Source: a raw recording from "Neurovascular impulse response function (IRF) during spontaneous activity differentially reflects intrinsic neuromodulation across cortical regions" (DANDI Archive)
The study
The authors use widefield imaging of dorsal cortex in awake, head-fixed mice to ask how spontaneous neuronal activity relates to haemodynamics, and whether neuromodulators and arousal matter to that relation.

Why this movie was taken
It is one of many recordings, some made before and after noradrenergic receptor blockade. Here a male Thy1-jRGECO1a mouse (Thy1_307, implanted cannula, window over one hemisphere, anterior up) is filmed 80 to 90 min after injection, with no stimulus. Left: jRGECO1a, population neuronal calcium. Right: the same field, total haemoglobin from reflectance (blood volume). Brighter is more, relative to each pixel's clip median; black is outside the exposed cortex. Ranges: calcium -9.0 to +20.1% dF/F; haemoglobin -2.1 to +4.1 uM. The clip covers 54 s in 181 frames, 0.3 s apart; every second haemoglobin frame is interpolated. Recorded whisking is highest at 26 to 28 s and body movement at 24 to 26 s; pupil diameter reads 0 from 26 to 34 s, for an unstated reason. Single cells are not resolved; data are smoothed and corrected for haemoglobin absorption, but vessel artefacts can remain, and motion and bleaching were not further corrected. Scale is not recorded. The norepinephrine sensor is not shown.

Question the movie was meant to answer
Under noradrenergic blockade, how do spontaneous calcium and blood volume vary across cortex and time, and how are they related?

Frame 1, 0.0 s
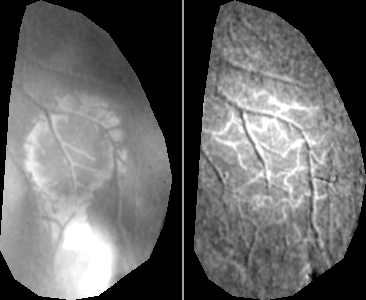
The system is one hemisphere of awake mouse dorsal cortex, where excitatory neurons expressing jRGECO1a report pooled calcium entry linked to spiking and synaptic drive. Active neurons and their interneuron and astrocyte partners normally release dilators such as nitric oxide, prostaglandins and potassium, so arterioles widen and blood volume rises about a second later. Noradrenaline from the locus coeruleus, released with arousal, normally excites or tunes cortical cells and can constrict arterioles. With its receptors blocked, the experiment asks how closely blood volume still follows calcium.

The cortex is already active, and unevenly so. Neurons in a posterior patch, probably visual cortex, are strongly elevated, while frontal cortex is low. In the middle of the hemisphere, probably over somatosensory and parietal cortex, calcium forms a ring around a less active centre. This could be the front of an outward-moving wave, or a fixed regional or tissue boundary; one frame cannot decide, and vessel-shaped lines there may be residual absorption.

Total haemoglobin is raised along fine branching vessels in and around that ring, as expected of dilated pial arterioles, but not over the posterior patch. So calcium and blood volume do not match everywhere at this instant, perhaps because the vessels lag.

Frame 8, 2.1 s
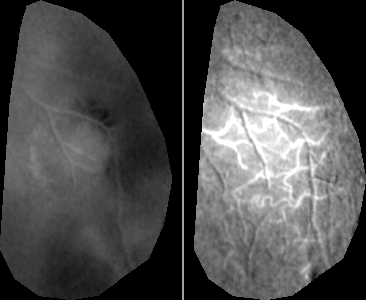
The central territory surges before the cortex falls quiet, and the arterioles above it keep filling, as expected if dilation lags activity. The posterior, probably visual, population loses its strong calcium elevation over about 1.2 s and rises weakly once more near 1.5 s. As it fades, lateral neurons burst at 0.6 s and the ring and its interior peak at 0.6 to 0.9 s, then fall by 1.5 s. By 2.1 s calcium is low across most of the hemisphere, especially laterally, with the interior least so.

The ring brightens and dims in place without expanding, which argues against my outward-wave suggestion. It is absent from this animal's pre-injection recording, where activity fills the same central area, so a permanent tissue or expression boundary is unlikely to be the whole cause; drug or brain state may shape it.

Total haemoglobin climbs in the central arteriole network and, more weakly, in the tissue between, where smooth muscle is probably still relaxing to earlier signals. It is also beginning to climb over the posterior patch, by roughly 0.3 uM, so lag can still explain much of the early mismatch there.

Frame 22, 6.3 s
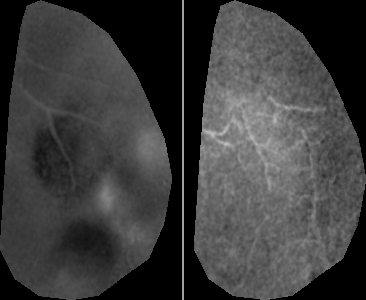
The central territory switches off, and its blood volume drains afterwards. Neurons there stay moderately active until 2.7 s, then calcium collapses below its clip median within 0.3 s, stays low with its deepest trough around 4.8 s, and has only partly recovered by 6.3 s. Total haemoglobin peaks in the overlying arterioles near 3.0 s and loses roughly two thirds of its elevation by 6.3 s, as expected if smooth muscle regains tone once dilating signals wane. The haemoglobin is still falling as calcium recovers, so the calcium dip is not simply a copied absorption error.

The territory keeps the same round outline when high and when low, so its boundary is stable over these seconds.

Elsewhere, populations act separately. Lateral neurons burst at 3.3 s and again at 5.1 s. Posterior, probably visual, neurons are strongly active at 3.6 and 4.8 s, with quiet between, and are suppressed by 6.3 s, when a small group anterolateral to them is active. Posterior blood volume has meanwhile risen by about 0.8 uM from 0.0 s to a peak at 3.0 to 3.6 s, then fallen. That fits a delayed response to the strong burst at 0.0 s, although blood was rising centrally too.

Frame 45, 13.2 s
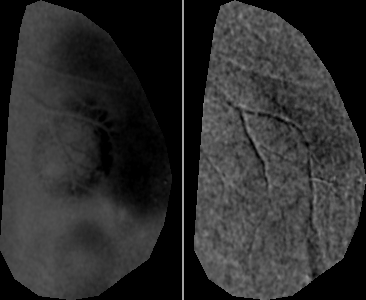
Cortical activity hops between populations, then rises broadly and collapses, while blood volume follows a slower course. Lateral and frontal neurons are active together from 7.5 to 8.1 s, the posterior population at 8.1 to 8.4 s, an anterolateral one at 8.7 to 9.0 s, and the posterior one again at 9.6 s. Because posterior neurons fire both before and after the anterolateral group, separate local events fit better than one slow spread. After a brief near-global quiet at 10.2 s, calcium is broadly raised at 10.8 s, mostly medially, then concentrates at the anterior edge of the central territory at 12.0 s. By 13.2 s lateral and frontal neurons are deeply quiet, perhaps through shared loss of excitatory drive.

The medial and posterior rim is higher than the interior at 10.8 s, and the lateral rim lower at 13.2 s, so different arcs of the rim follow different neighbours.

Haemoglobin keeps falling centrally, lowest around 10.8 to 12.0 s anterolateral to centre, then partly recovers. Lateral blood instead rises by about 0.4 uM from 7.2 to 10.2 s, consistent with delayed filling after the lateral burst.

A larger vessel tree alternates between bright and dark every second or so throughout. That rhythm fits a small repeated brain movement, perhaps breathing sampled slowly, better than filling and emptying.

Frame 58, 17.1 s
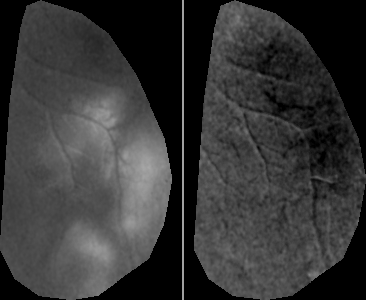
Neighbouring cortical populations now switch on and off within about a second, while blood volume drains slowly from anterolateral and frontal cortex. Neurons at the posterolateral edge of the central territory stir at 13.8 s, burst at 15.0 s and are quiet by 15.9 s. Lateral neurons fire at 16.2 to 16.5 s, dip at 16.8 s as the territory's anterior rim switches on, and fire again at 17.1 s. The posterior population, suppressed at 13.8 s, is mostly active from 15.9 s. Such brief, local alternation resembles up and down states, perhaps favoured by low noradrenergic drive. The steady, very small pupil would also suit drowsiness, although blockade itself may narrow it.

Haemoglobin falls progressively from 14.4 s over cortex whose neurons were deeply quiet at 13.2 s, including along fine branches that are probably constricting arterioles. This fits blood following that silence by a few seconds; the new lateral activity has not yet refilled them.

The larger vessels carry paired bright and dark edges that reverse rhythmically, so their earlier darkening was probably slight brain motion rather than emptying.

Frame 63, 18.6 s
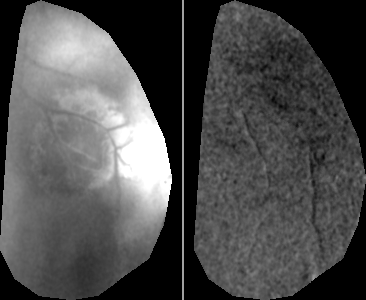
Lateral and frontal neurons switch on together in the largest calcium rise so far, straight after the central territory falls silent. The territory's anterior rim peaks around 17.4 to 17.7 s. Its posterior rim then drops by 18.0 s, and the whole rim is deeply quiet at 18.3 s, while lateral neurons are already firing again. Within the next 0.3 s the lateral population surges, frontal cortex and the anterior rim join, and posterior neurons go from active to slightly below their median. Such a jump suggests shared excitatory drive, perhaps through sensory-motor or thalamic connections, ending a local down state; recorded body movement and whisking stay at their usual low level, so movement is a less likely trigger.

The rim again swings more than the interior. Vessels look bright when tissue is low and dark when it is high, so they probably just dilute the neuronal signal.

Haemoglobin stays low frontally but recovers by nearly 1 uM laterally, consistent with delayed filling after the lateral activity of 15.3 to 17.1 s; the new surge has not yet had time to act.

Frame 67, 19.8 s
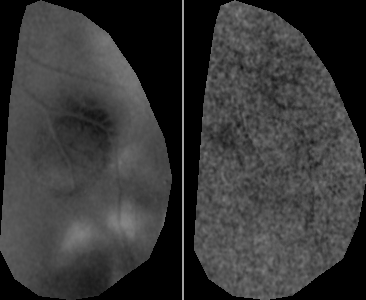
The lateral surge recruits the whole central territory, then shuts off, and activity moves to posterior neurons. At 18.9 s the rim lights all the way round, including its medial side, while lateral cells are still above the display range. By 19.2 s lateral calcium has collapsed but the rim lingers; it fades by 19.5 s, and by 19.8 s its anterior part and nearby interior are the quietest tissue there. Later recruitment through local connections, or slower calcium clearance in rim cells, could explain the lag; the final silence probably marks a new down state.

Posterior neurons, slightly suppressed at 18.9 s, switch on at 19.2 s, narrow to a focus, and are joined by a posterolateral focus at 19.8 s, while the most posterior cells stay quiet.

Haemoglobin continues to rise over lateral cortex, by about 0.4 uM in 1.2 s, and frontal cortex becomes less depleted, while a small medial patch is lower. The climb began before the surge, so earlier lateral activity probably started it. Paired vessel edges come and go as part of a rhythm present all along, so they are more likely breathing-linked brain motion than a twitch caused by the surge.

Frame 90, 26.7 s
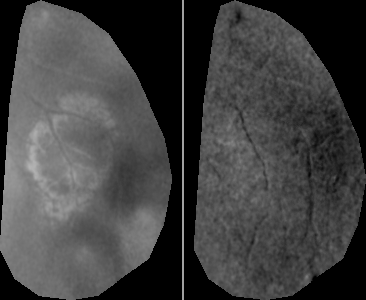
Cortical activity passes from lateral and anterolateral neurons to the central territory, and blood volume follows a few seconds behind. Lateral neurons burst at 20.7 s and the anterolateral population fires strongly at 21.0 s while the territory is silent. By 21.6 s the whole rim and interior have switched on with medial cortex; by 22.2 s lateral cells are quiet and the rim is brightest medially. It then breaks up: at 24.3 s a small medial focus is weakly active while the anterolateral rim is deeply quiet, so its parts can fire separately within a stable boundary.

Haemoglobin has been rising over lateral, frontal and anterolateral cortex since about 18 s and peaks near 23 s, more than 2 uM above its low at 16.8 s in anterolateral cortex. That fits dilation after the 18.6 s surge with the 20.7 to 21.6 s bursts added. It then fades, and lateral cortex is depleted by 26.7 s after seconds of low calcium, while medial cortex partly refills. Coupling therefore persists here under blockade.

Medial cortex and the rim switch on again at 25.8 s and peak at 26.1 to 26.4 s, around the recorded body movement and whisking, so behaviour-linked drive is plausible. Vessel edges may reflect brain displacement rather than constriction.

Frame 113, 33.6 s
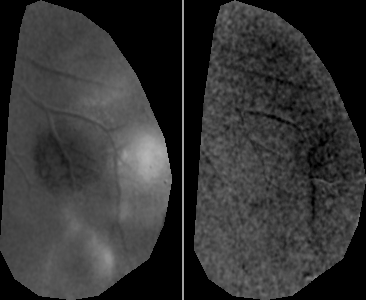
Medial cortex refills after its own burst while lateral cortex drains, so blood volume still follows calcium region by region under blockade. The medial rim and interior stay active to 27.9 s, and haemoglobin peaks there around 28.2 s, about 2 s after the burst's peak, along branches that are probably dilating arterioles, then fades. Lateral neurons, quiet at 26.7 to 27.9 s, fire briefly at 29.1 s and fall silent with most of the hemisphere at 30.0 s. Lateral haemoglobin keeps falling to its lowest near 31.2 s, so that short burst probably could not offset the quiet around it.

Activity then returns at the anterolateral rim at 31.2 s and in lateral cortex from 31.5 s, where it is kept up with little break to 33.6 s, strongest along the lateral rim at first and then in a lateral focus. Lateral blood begins to recover within a second or two of this onset. Frontal cortex loses blood without a matching deep calcium drop, so other vascular influences may act.

The territory's interior holds an active focus at 32.4 s and is deeply quiet at 33.6 s, so its cells are not uniformly weak responders. Paired vessel edges at 30.0 s suggest brain motion.

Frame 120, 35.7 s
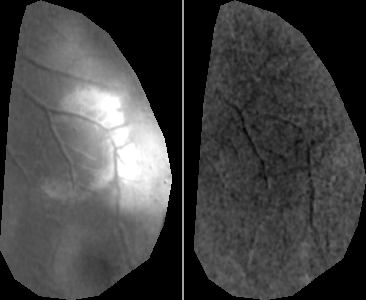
Lateral neurons now fire in repeated bursts roughly 0.9 s apart, each a partly different ensemble, while blood volume tracks only their slower average. The lateral focus peaks at 33.9 s and fades by 34.2 s. At 34.8 s the lateral population fires again and brings in the anterolateral rim, then drops by 35.1 s. By 35.7 s that rim exceeds the display range. Posterior neurons fire together with the 33.9 s burst, are below their median during the one at 34.8 s and near it at 35.7 s. Their relation to lateral bursts is therefore not fixed, as expected if separate up and down states only sometimes coincide.

The territory's interior stays quiet through the 34.8 s burst, then rises with its lateral and posterior rim at 35.7 s, so recruitment across the boundary is not automatic.

Lateral cortex, depleted at 33.6 s, refills by about 1 uM by 35.7 s, while central blood falls after the interior's silence. Both fit a vascular response that integrates over seconds. Vessel edges at 34.2 and 35.4 s probably reflect brain motion.

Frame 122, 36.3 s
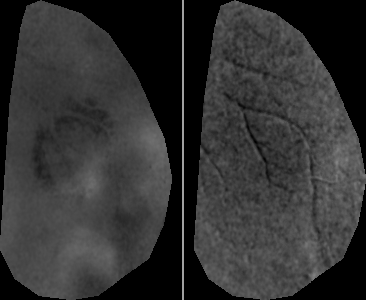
The lateral burst shuts off within 0.6 s, and the central territory's rim again goes quiet after its neighbours. By 36.0 s lateral calcium has fallen by about two thirds, while the lateral and anterolateral rim stays elevated. By 36.3 s the anterior and medial rim is the quietest tissue, leaving only a weak posterolateral rim focus and some activity at the far lateral edge. The 18.6 to 19.8 s surge ended in the same order. This time the rim was already high before the lateral drop, so late recruitment explains its lag less well; slower calcium clearance or a higher, clipped peak is likelier. A fall this fast, quicker than the indicator's half-decay of about 0.4 s in mouse visual cortex (PMC4846379), suggests that firing stopped abruptly, probably a shared down state.

Posterior neurons brighten modestly as an arc around a still-quiet centre.

Lateral haemoglobin climbs past its clip median, probably from the earlier bursts, since dilation from this one has hardly had time. The paired vessel edges suggest brain motion, so those lines say little about vessel calibre.

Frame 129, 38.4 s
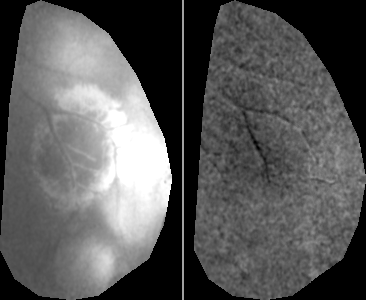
Activity passes from posterior neurons toward lateral cortex, then a much larger lateral surge breaks out. Posterior, probably visual, neurons switch on at 36.6 s and peak near 36.9 s. By 37.2 s the posterolateral cortex is active while the central territory is deeply quiet. At 37.8 s activity lies along the territory's posterolateral edge, and the posterior cells are suppressed. This order suggests spread through local excitatory connections, though separate local up states could look the same.

The surge is different: between 38.1 and 38.4 s lateral neurons exceed the display range and the rim and frontal cortex join, which favours shared thalamic or long-range drive over slow spread. A posterior focus rises with them, so lateral surges need not suppress posterior cells.

Lateral haemoglobin reaches a peak near 37.2 s, about 2.7 uM above its low at 31.2 s. That is among the largest refillings in the clip and fits dilation summed over the run of lateral bursts from 31.5 to 35.7 s. Posterior blood volume has risen only as much as elsewhere 1.5 s after its own burst, so a local response there is not yet evident. The new surge is too recent to have changed blood volume.

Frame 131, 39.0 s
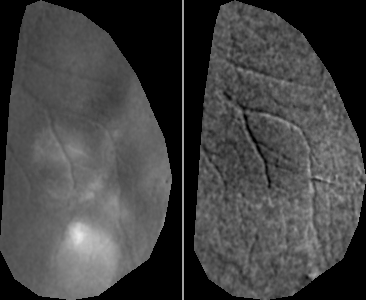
The lateral surge shuts off, leaving posterior neurons as the main active group. At 38.7 s most lateral cells are still strongly active though back in the display range, while an anterolateral strip beside the central territory, crossed by branching vessels, still exceeds it. By 39.0 s lateral cortex, strip, rim and frontal cortex have all collapsed, with cortex anterolateral to the territory now quietest. The strip outlasts its neighbours by no more than about 0.3 s here, and clipping of the lateral peak makes even that uncertain; a shared loss of drive fits as well as a sequence.

The territory's interior does not fall as far as its rim and stays modestly active medially, so this down state is not shared by all cells there.

Posterior neurons broaden their activity while the lateral surge is still high at 38.7 s, then concentrate it at their anterior edge, perhaps by local spread.

Haemoglobin shows no clear new lateral filling yet, as expected this early. Paired vessel edges are prominent, but they follow their own rhythm rather than the surges, and recorded body movement is unchanged, so breathing-linked motion is likelier than a twitch.

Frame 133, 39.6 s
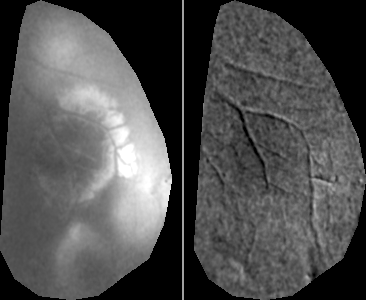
Lateral cortex launches another surge about 0.9 s after the last, and activity moves forward while most posterior neurons switch off. At 39.3 s lateral and posterolateral neurons fire strongly and the territory's lateral rim joins, but frontal cortex is still fairly quiet. By 39.6 s lateral calcium is still climbing, the anterolateral strip exceeds the display range, and the anterior rim and a frontal focus are active. This order suggests recruitment through lateral-to-frontal, perhaps sensory-motor, connections, though staggered thalamic input could also produce it.

The strip therefore starts later too, so late recruitment may contribute to its late shut-off. Its apparent segments are probably one active population crossed by absorbing vessels.

Posterior neurons retain only an anteromedial arc, and the territory's interior takes little part.

Haemoglobin is about 1 uM higher laterally than centrally. That difference was already present before the 38.4 s surge and has not grown, so it probably reflects the earlier run of lateral bursts. Paired vessel edges reverse within 0.6 s, too fast for calibre change.

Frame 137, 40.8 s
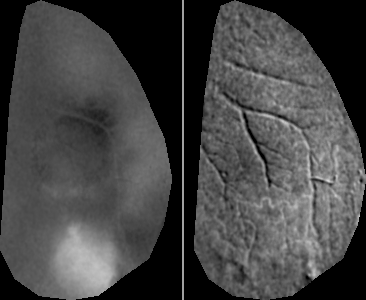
Lateral cortex shuts down after its surge, and posterior, probably visual, neurons fire once it wanes. The anterolateral strip falls back into range by 39.9 s, while the anterior rim lingers. By 40.2 s both have collapsed, leaving a quiet focus at the anterolateral rim that deepens by 40.8 s, probably a local down state, although cortex farther lateral stays active. The shutdown is therefore staggered. Posterior neurons broaden their arc at 39.9 s, are suppressed at 40.2 s, and fire together strongly from 40.5 s. That swing favours fresh shared drive, perhaps thalamic, over continued spread of the arc.

Total haemoglobin begins to rise across most of the hemisphere by 40.8 s, clearly in fine, winding vessels along the central territory's posterior margin and in anterior, lateral and posterior cortex. These are probably arterioles dilating after the 38.1 to 39.6 s surges and the posterior firing at 36.9 to 39.0 s, since the newest posterior burst is too recent. Larger vessels' paired edges mostly reverse, indicating motion; their near-absence at 40.5 s is interpolation.

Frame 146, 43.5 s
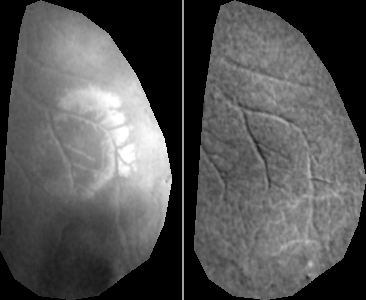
The cortex passes through repeated quiet periods and then launches another lateral-to-frontal surge, while the vessels fill from earlier activity. Posterior neurons keep firing to 41.4 s as lateral cortex falls silent, then drop off by 41.7 s. At 42.0 s most of the hemisphere is low and the central territory's rim is quieter than its interior, probably a shared down state. Posterior neurons fire again at 42.3 s with weak anterolateral activity, a posteromedial focus in the territory follows at 42.6 s, and the territory and frontal cortex are silent at 42.9 s. By 43.2 s far-lateral and posterior neurons are active together with the strip, and by 43.5 s the rim and frontal cortex have joined while posterior neurons are quiet. Late recruitment of the rim is supported again; the fast posterior collapse suggests withdrawn drive or long-range inhibition.

Haemoglobin rises over nearly the whole hemisphere to a peak at 41.4 to 42.6 s, most over lateral cortex and the anterior rim, with fine branches and a posterior arc standing out, then fades slowly. This follows the 38.4 and 39.6 s surges by 2 to 3 s and is probably real arteriolar filling, with posterior cortex responding too. The new surge is too recent to have added blood.

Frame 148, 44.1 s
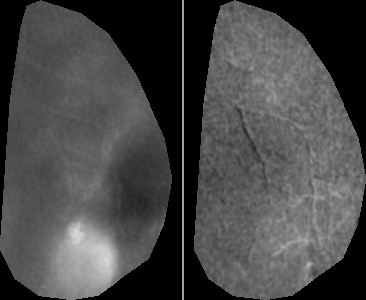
Posterior, probably visual, neurons rebound from deep quiet to a strong burst within 0.6 s as the lateral surge shuts down. By 43.8 s far-lateral calcium has fallen sharply and the posterior end of the anterolateral strip has dimmed, while its anterior segments and the territory's rim stay raised. The shutdown therefore moves forward, roughly as recruitment did. A small group on the posterior population's lateral side is already active; by 44.1 s the whole rounded patch has joined, strongest at its anteromedial edge. Fast spread inside one area is possible, as is staggered thalamic drive or rebound from inhibition.

Lateral cortex is now the quietest tissue, probably in a down state, while the rim settles only to moderate levels. The rim's deep silence after earlier surges is therefore not obligatory.

Haemoglobin stays raised in the posterior arc and the fine branches behind the territory, even as the larger vessels' paired edges weaken, which supports real arteriolar filling. That blood preceded this burst, so it probably reflects earlier activity.

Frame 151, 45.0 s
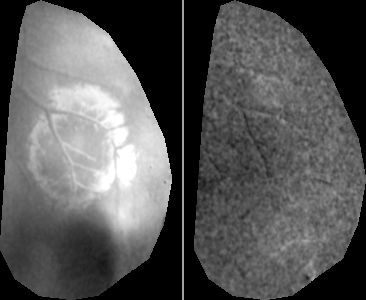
The central territory falls silent, then joins the broadest calcium surge of the recent series, while blood volume declines. At 44.4 s the whole rim is deeply quiet, darkest anteriorly, so I was wrong to say it escaped the down state: its silence simply came later. Posterior neurons are still active then, and a faint focus remains at the territory's posterolateral edge. By 44.7 s lateral cortex, the strip and the posterolateral rim are rising as posterior activity wanes. By 45.0 s the rim is active all round, the strip exceeds the display range, and frontal cortex has joined, while posterior neurons are deeply suppressed. The lateral lead suggests local recruitment, but the near-synchronous jump points to shared thalamic or long-range drive, with posterior inhibition or withdrawn drive.

Haemoglobin falls over most of the hemisphere, and the fine branches and posterior arc fade, probably as arterioles regain tone after the quiet of 42 to 43 s. Only 1.5 s has passed since the 43.5 s surge, less than the lag seen after earlier ones, so its vascular effect cannot yet be judged. The new surge is too recent to add blood.

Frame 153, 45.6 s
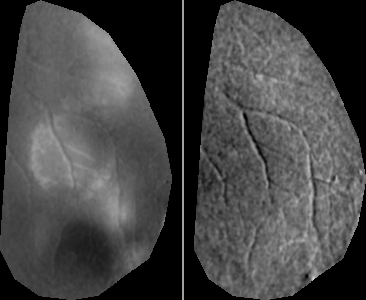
The broad surge shuts down from lateral to medial, without the posterior rebound that followed the previous one. By 45.3 s far-lateral calcium has dropped and the anterolateral strip is fading, while the anterior rim remains strongly active. By 45.6 s strip, lateral rim and anterior rim have all collapsed, probably into a local down state. Neurons in the medial part of the central territory stay active, interior now about as much as rim, as do a posterolateral band and an anterolateral frontal patch. These cells may still receive drive, or their calcium may clear more slowly.

Posterior, probably visual, neurons stay deeply suppressed, though over a smaller area. Lateral shutdown alone therefore does not release a posterior burst within 0.6 s, which weakens simple rebound as the explanation at 44.1 s.

Haemoglobin stops falling and edges up, most over the anterior rim, which would suit the start of a response to the 43.5 s surge. Paired edges along the large vessels belong to the recurring brain motion rather than to calibre change.

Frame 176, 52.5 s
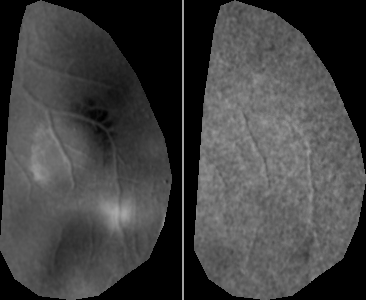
Blood refills after the preceding surges, and the central territory then fires in a surge that leaves frontal and most anterolateral cortex out. Haemoglobin rises to a peak at 46.8 s over anterior and lateral cortex, about 3 s after the 43.5 s surge and 2 s after the next. Posterior neurons are active at 46.8 s while lateral cortex is quiet. At 47.7 to 48.0 s medial and posterolateral neurons and the rim are high, with the posterior rim widened into a bright band, but frontal cells are quiet. Frontal recruitment is therefore not obligatory. The lateral and anterior rim falls silent at 48.6 s and fires anew at 48.9 to 49.2 s, before a broad down state deepest at 50.4 s. A strong lateral burst follows at 50.7 to 51.0 s, while posterior neurons reach their deepest suppression. Activity returns medially at 51.3 s, then narrows to a posterolateral focus and the medial rim by 52.5 s.

Haemoglobin rises modestly over the territory and more medially at 50.4 to 52.2 s, which fits arteriolar dilation 2 to 4 s after the 48.0 s surge, while frontal and lateral blood is lower than at 48 s. Posterior blood volume, fading since 46.8 s, steadies near 0.3 uM despite the suppression. Timing supports coupling under blockade, but cannot show whether blockade changed it.

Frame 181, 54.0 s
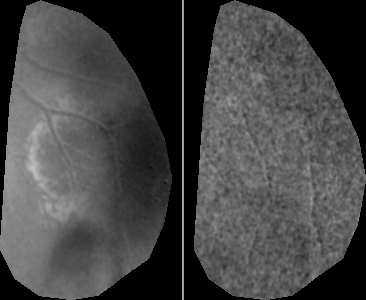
The central territory's rim is recruited piece by piece from two active groups, then shuts down from its lateral side. The medial rim strengthens by 52.8 s as activity joins it along the posterior rim. The posterolateral focus surges at 53.1 s and takes in the lateral rim, and only at 53.4 s do the anterior rim and adjoining cortex rise. This order supports spread through local connections, though staggered thalamic drive remains possible. By 54.0 s lateral cortex is deeply quiet, probably in a down state, while medial and posterior rim neurons are still fading. Posterior, probably visual, neurons take no clear part, staying mostly near their clip median and so below their active neighbours.

Haemoglobin drifts down, with no new filling expected within a second. Strong paired vessel edges at 53.4 s, weak by 54.0 s, suggest brain motion.

Across the clip, blood volume follows calcium by about 3 s, most clearly in lateral and anterolateral cortex, and later, by about 5 s, posteriorly. Coupling therefore persists under blockade; whether blockade altered it needs comparison with the pre-injection state.

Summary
Cortical neurons fire in brief, regionally patterned population events, and blood volume follows their more sustained activity, probably through arteriolar dilation. At 0.0 s posterior, probably visual, neurons and the rim of a central territory are active, and fine vessels are already filled. Central calcium collapses at 3.0 s and haemoglobin drains over the following seconds, while posterior blood peaks at 3.0 to 3.6 s. Activity then moves between populations, with deep lateral and frontal quiet at 13.2 s before depletion there.

Lateral-to-frontal surges erupt at 18.6, 38.4, 39.6, 43.5 and 45.0 s, and end within about a second, often with the territory's rim shutting down late. Anterolateral blood rises by more than 2 uM between 16.8 and 23.4 s, around the first of these. Medial cortex and the rim switch on at 21.6 s and again at 25.8 s, the second time near recorded movement and whisking, and medial blood peaks near 28.2 s while lateral cortex drains. A run of lateral bursts from 31.5 to 35.7 s precedes a lateral refilling of about 2.7 uM by 37.2 s. Broad filling at 41.4 to 42.6 s and again at 46.8 s follows the later surges. A central surge at 48.0 s precedes central and medial filling at 50.4 to 52.2 s. By 54.0 s lateral neurons are quiet while the medial rim fades.

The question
Partly answered. Under blockade, calcium varies by region and within fractions of a second, whereas haemoglobin changes over seconds. Blood follows calcium with a typical best lag of about 3.3 to 3.6 s and a moderate correlation of about 0.4, with almost none at zero lag. Coupling is clearest laterally (0.52 to 0.57 at 3.3 s), and slower posteriorly (0.46 at about 5 s). Surges overlap, so single responses cannot be isolated, and a rhythmic brain motion, perhaps breathing, marks the large vessels. This movie alone cannot show whether blockade changed coupling. In the same mouse the best lag is about 0.6 s before injection and 2.1 s at 30 to 40 min after it, which fits slower coupling under blockade. However, this is one animal with one clip per condition, and its pupil and movement also fell greatly, so a drowsy or sleep-like state could be responsible. One arousal episode cannot establish arousal's role.

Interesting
1. The central territory keeps a fixed outline, and its rim is often more conspicuous than its interior (0.0, 21.6, 54.0 s). The ring is absent before injection in this mouse, when two active patches fill the interior, probably limb somatosensory cortex, and present with the same outline at 30 to 40 min. A permanent difference in expression or tissue is therefore unlikely alone; drug action, brain state or reduced movement-related input to the interior may reveal a functional border. I am confident of the pattern, not the cause. A vehicle injection, sleep recording and sensory mapping would test it.

2. Posterior neurons are sometimes suppressed during lateral surges (43.5, 45.0, 50.7 s) but sometimes join them (33.9, 38.7 s), and over the clip the two regions are weakly positively correlated (0.15). Striking alternation therefore seems occasional rather than a rule, perhaps because separate up and down states only sometimes coincide. Longer recordings with electrophysiology would test it.

3. Vessels seem to integrate activity over seconds: repeated lateral bursts precede large, lasting refilling, while a short isolated burst at 29.1 s does not stop the draining. Posterior filling is slower. I am moderately sure. Optogenetic drive of varied duration in each region, with arteriole diameter imaging before and after blockade, would test it.

